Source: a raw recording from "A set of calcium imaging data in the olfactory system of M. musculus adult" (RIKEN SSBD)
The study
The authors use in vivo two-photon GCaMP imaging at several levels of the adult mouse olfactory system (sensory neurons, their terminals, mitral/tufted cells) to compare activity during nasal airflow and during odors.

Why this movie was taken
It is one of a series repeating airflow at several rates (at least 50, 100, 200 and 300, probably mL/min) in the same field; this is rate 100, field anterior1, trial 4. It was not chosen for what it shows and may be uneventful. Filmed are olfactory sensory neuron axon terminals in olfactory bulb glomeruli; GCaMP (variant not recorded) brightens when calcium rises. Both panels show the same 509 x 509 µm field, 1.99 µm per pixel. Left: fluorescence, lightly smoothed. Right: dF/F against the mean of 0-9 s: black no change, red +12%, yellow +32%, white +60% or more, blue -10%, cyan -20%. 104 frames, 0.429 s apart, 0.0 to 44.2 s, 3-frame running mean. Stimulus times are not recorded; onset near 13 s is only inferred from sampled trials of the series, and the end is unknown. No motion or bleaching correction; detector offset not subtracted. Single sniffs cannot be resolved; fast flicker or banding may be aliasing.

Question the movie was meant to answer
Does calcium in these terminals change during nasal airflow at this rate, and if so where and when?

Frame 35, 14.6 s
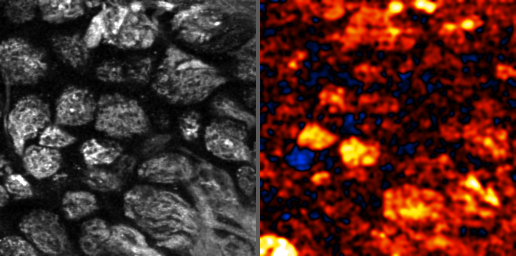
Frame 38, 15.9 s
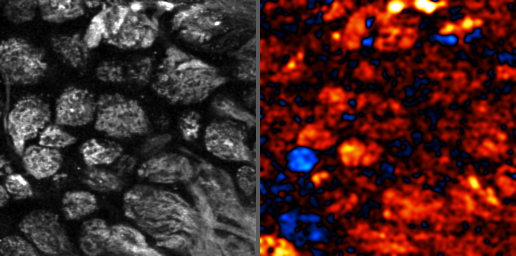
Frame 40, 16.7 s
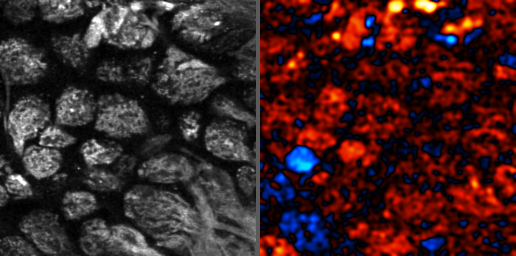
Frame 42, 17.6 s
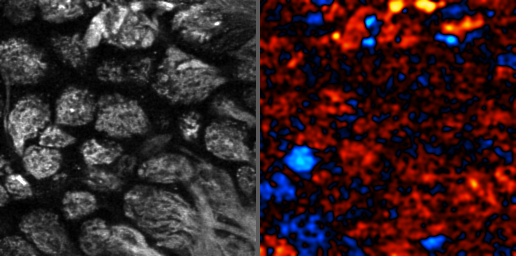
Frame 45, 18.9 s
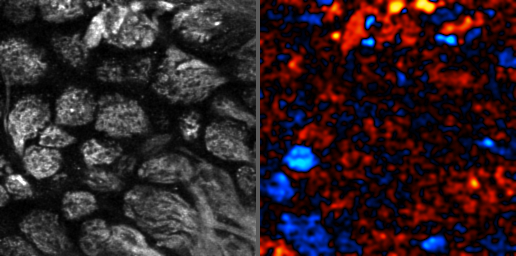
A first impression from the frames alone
Whole-glomerulus drop of terminal calcium during the airflow window, while its touching neighbour is excited. Seen: the round glomerulus darkens uniformly within its own border from about 14.2 s, reaches about 15% below baseline, stays low until about 23 s and recovers by about 29 s. The wedge it touches is near +30% when the drop begins. The drop outlasts the wedge's excitation, so it does not simply mirror it. Established: sensory neurons fire spontaneously, and GABA_B and D2 receptors can reduce calcium entry into their terminals. Inference: airflow may lower tonic firing in one receptor channel, by inverse agonism, dilution of a background odor or less mechanical drive, or it may recruit presynaptic inhibition from other glomeruli. A sustained negative airflow signal would mean that flow information is signed at the first synapse.

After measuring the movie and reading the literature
Airflow repeatedly dims one olfactory glomerulus
In six of six recordings of one spot in a mouse's olfactory bulb, around the time air was probably blown through the nose, one cluster of smell-nerve endings lost calcium-sensor light while the cluster touching it gained it, and the loss was largest at the highest airflow setting.

The control that would decide this, a trial without airflow or with a calcium-insensitive dye, does not exist here, and stimulus times are not recorded. Cause is therefore untested.

Sensory axons of one receptor type gather in one glomerulus and have a resting calcium level that could go down as well as up. In this trial a bright round glomerulus dims from about 14.2 s and averages 16% below baseline at 16-23 s, while the one touching it peaks at over +30% and has largely relaxed by 17 s. The first reader's observation holds.

It is more than noise: 11 baseline standard deviations after removing field-wide fluctuations, 97% of interior pixels down by over 5%, dark surround not dimmed. In-plane motion does not explain it: the area moves at most 0.08 pixel between baseline and dip, and a whole pixel would change it by about 2%. Depth is less secure. The change in its texture correlates weakly (0.23-0.29) with the difference between two movies taken at slightly different positions. Blood volume is also open. Averaging and excerpting could blur the onset but not create the drop.

The drop appears in six of six movies of this one glomerulus, never before 13 s: -12% at 50, -16 to -19% at 100 (three movies), -24% at 200, -35% at 300. Only one movie each stands behind 50, 200 and 300. At 100 to 300 it holds until about 24 s and then recovers faster, when the excited glomeruli at 200 and 300 also switch off; at 50 it fades from 16 s. Recovery is incomplete after normalisation, leaving 3-7% at 35-44 s.

Few glomeruli do this. Of 28 patches two fall by over 5% in all six movies. A third falls too but weakens at 300. Only the round one is ordered by rate, and brightness does not predict who falls.

Two causes remain. Inhibition from excited glomeruli fits the close relation between drop and sustained excitation (r = -0.97 over six movies), but flow rate changes with both. Against it, at 100 the drop holds while the measured excitation has mostly faded, and other close neighbours are spared. Reduced firing of that receptor's neurons fits as well. A negative airflow signal at the first synapse is allowed, not shown.

The nearest paper opened, PMC13116878, shows tonic glomerular activity that depends on airflow. PMC6597857 shows clean-air suppression of output neurons. What may be new is an airflow-linked decrease in sensory terminals. The probable source paper could not be read, and its Figure 1D may already show it.

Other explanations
1. Axial movement or focus (about 10%). For: change in the round glomerulus's texture correlates 0.23-0.29 with a depth/trial-difference template, sham -0.11 to 0.10; base-dip texture correlation falls to 0.895 at 300; adjoining red/blue spots at the top of the field. Against: the template is an imperfect depth proxy and the correlation weak; no in-plane shift; a near whole-disc fall while abutting tissue rises or stays flat; the ratio map repeats across movies (r 0.84-0.91), which fits local biology and also a stereotyped movement.
2. Blood volume or vessel absorption (about 8%). For: slow recovery, residual undershoot. Against: glomerular border, ring not dimmed. No vessel channel.
3. Bleaching, detector sag (<2%): recovers mostly, not global. The small late residual (-3 to -7%) could include bleaching.
4. Mirror of the wedge (<2%): time courses differ.
5. Return from an elevated baseline, or adaptation (about 5%): the incomplete recovery after normalisation is for it; partial recovery is against it.
6. Processing: 3-frame averaging, smoothing and frame excerpting blur onset by about 0.4 s but cannot make a drop of >10 s in one glomerulus. The dF/F baseline only scales it; the fluorescence panel shows it too. Unsubtracted offset would make the true fraction larger.

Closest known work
Nearest opened: PMC13116878: basal glomerular calcium maps in awake mice; tonic activity depends on OSN spiking and nasal airflow; nostril plugging lowers it; some glomeruli slightly rise or fall with clean air or odor. Same: tonic level that can go down glomerulus by glomerulus. Differs: mixed cell types, slow measurements, and overall airflow supports activity. Left as new, if the source paper does not show it: a within-trial airflow-linked drop in an OSN-terminal glomerulus, largest at the highest rate. It summarises Iwata 2017 as airflow responses in about 50% of OSN glomeruli.
PMC6597857 (opened): clean-air inhalation suppresses some tufted and mitral cells (21/231, 2/89); output neurons, not OSN terminals.
PMC7335155 (opened): odor antagonism in OSN terminals and somata, naming GABA_B/D2 as an alternative at terminals; mixtures, not airflow. It cites Inagaki et al. 2020 'Widespread inhibition, antagonism, and synergy in mouse OSNs in vivo' (not available, title only).
PMC12506969 (opened): airflow discrimination; cites rate-dependent increases; passages returned do not describe OSN decreases.
PMC5676773 (not opened, abstract): odor inhibits constitutive OSN firing in Drosophila.
PMC9352350, PMC9354957 (opened): passages returned report no airflow-evoked OSN suppression.

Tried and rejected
In-plane drift and blur rejected. Depth template: weak positive correlation, so axial change is not rejected. Brighter patches falling more, as high tonic calcium might predict: no relation (r = -0.13, 28 patches). General rate scaling of falling glomeruli: rejected; row 181 is not ordered at 50-100 and row 238 weakens from -14.1% at 100 to -5.7% at 300. 2 of 28 patches fall by >5% in all six movies, including this one; row 238 falls in all six but is -4.4% at 300 by patch mask, and a small dim patch (row 73, col 142) is -3.9 to -10.2%. Two top patches (rows 27 and 33) turn from up at 50-100 to -9.0 and -8.4% at 300, near the suspect spots. A held drop at every rate: rejected, it fades at 50. Onset lag behind the wedge (0.4-1.3 s): not used, since 3-frame averaging, threshold and indicator decay could produce it.

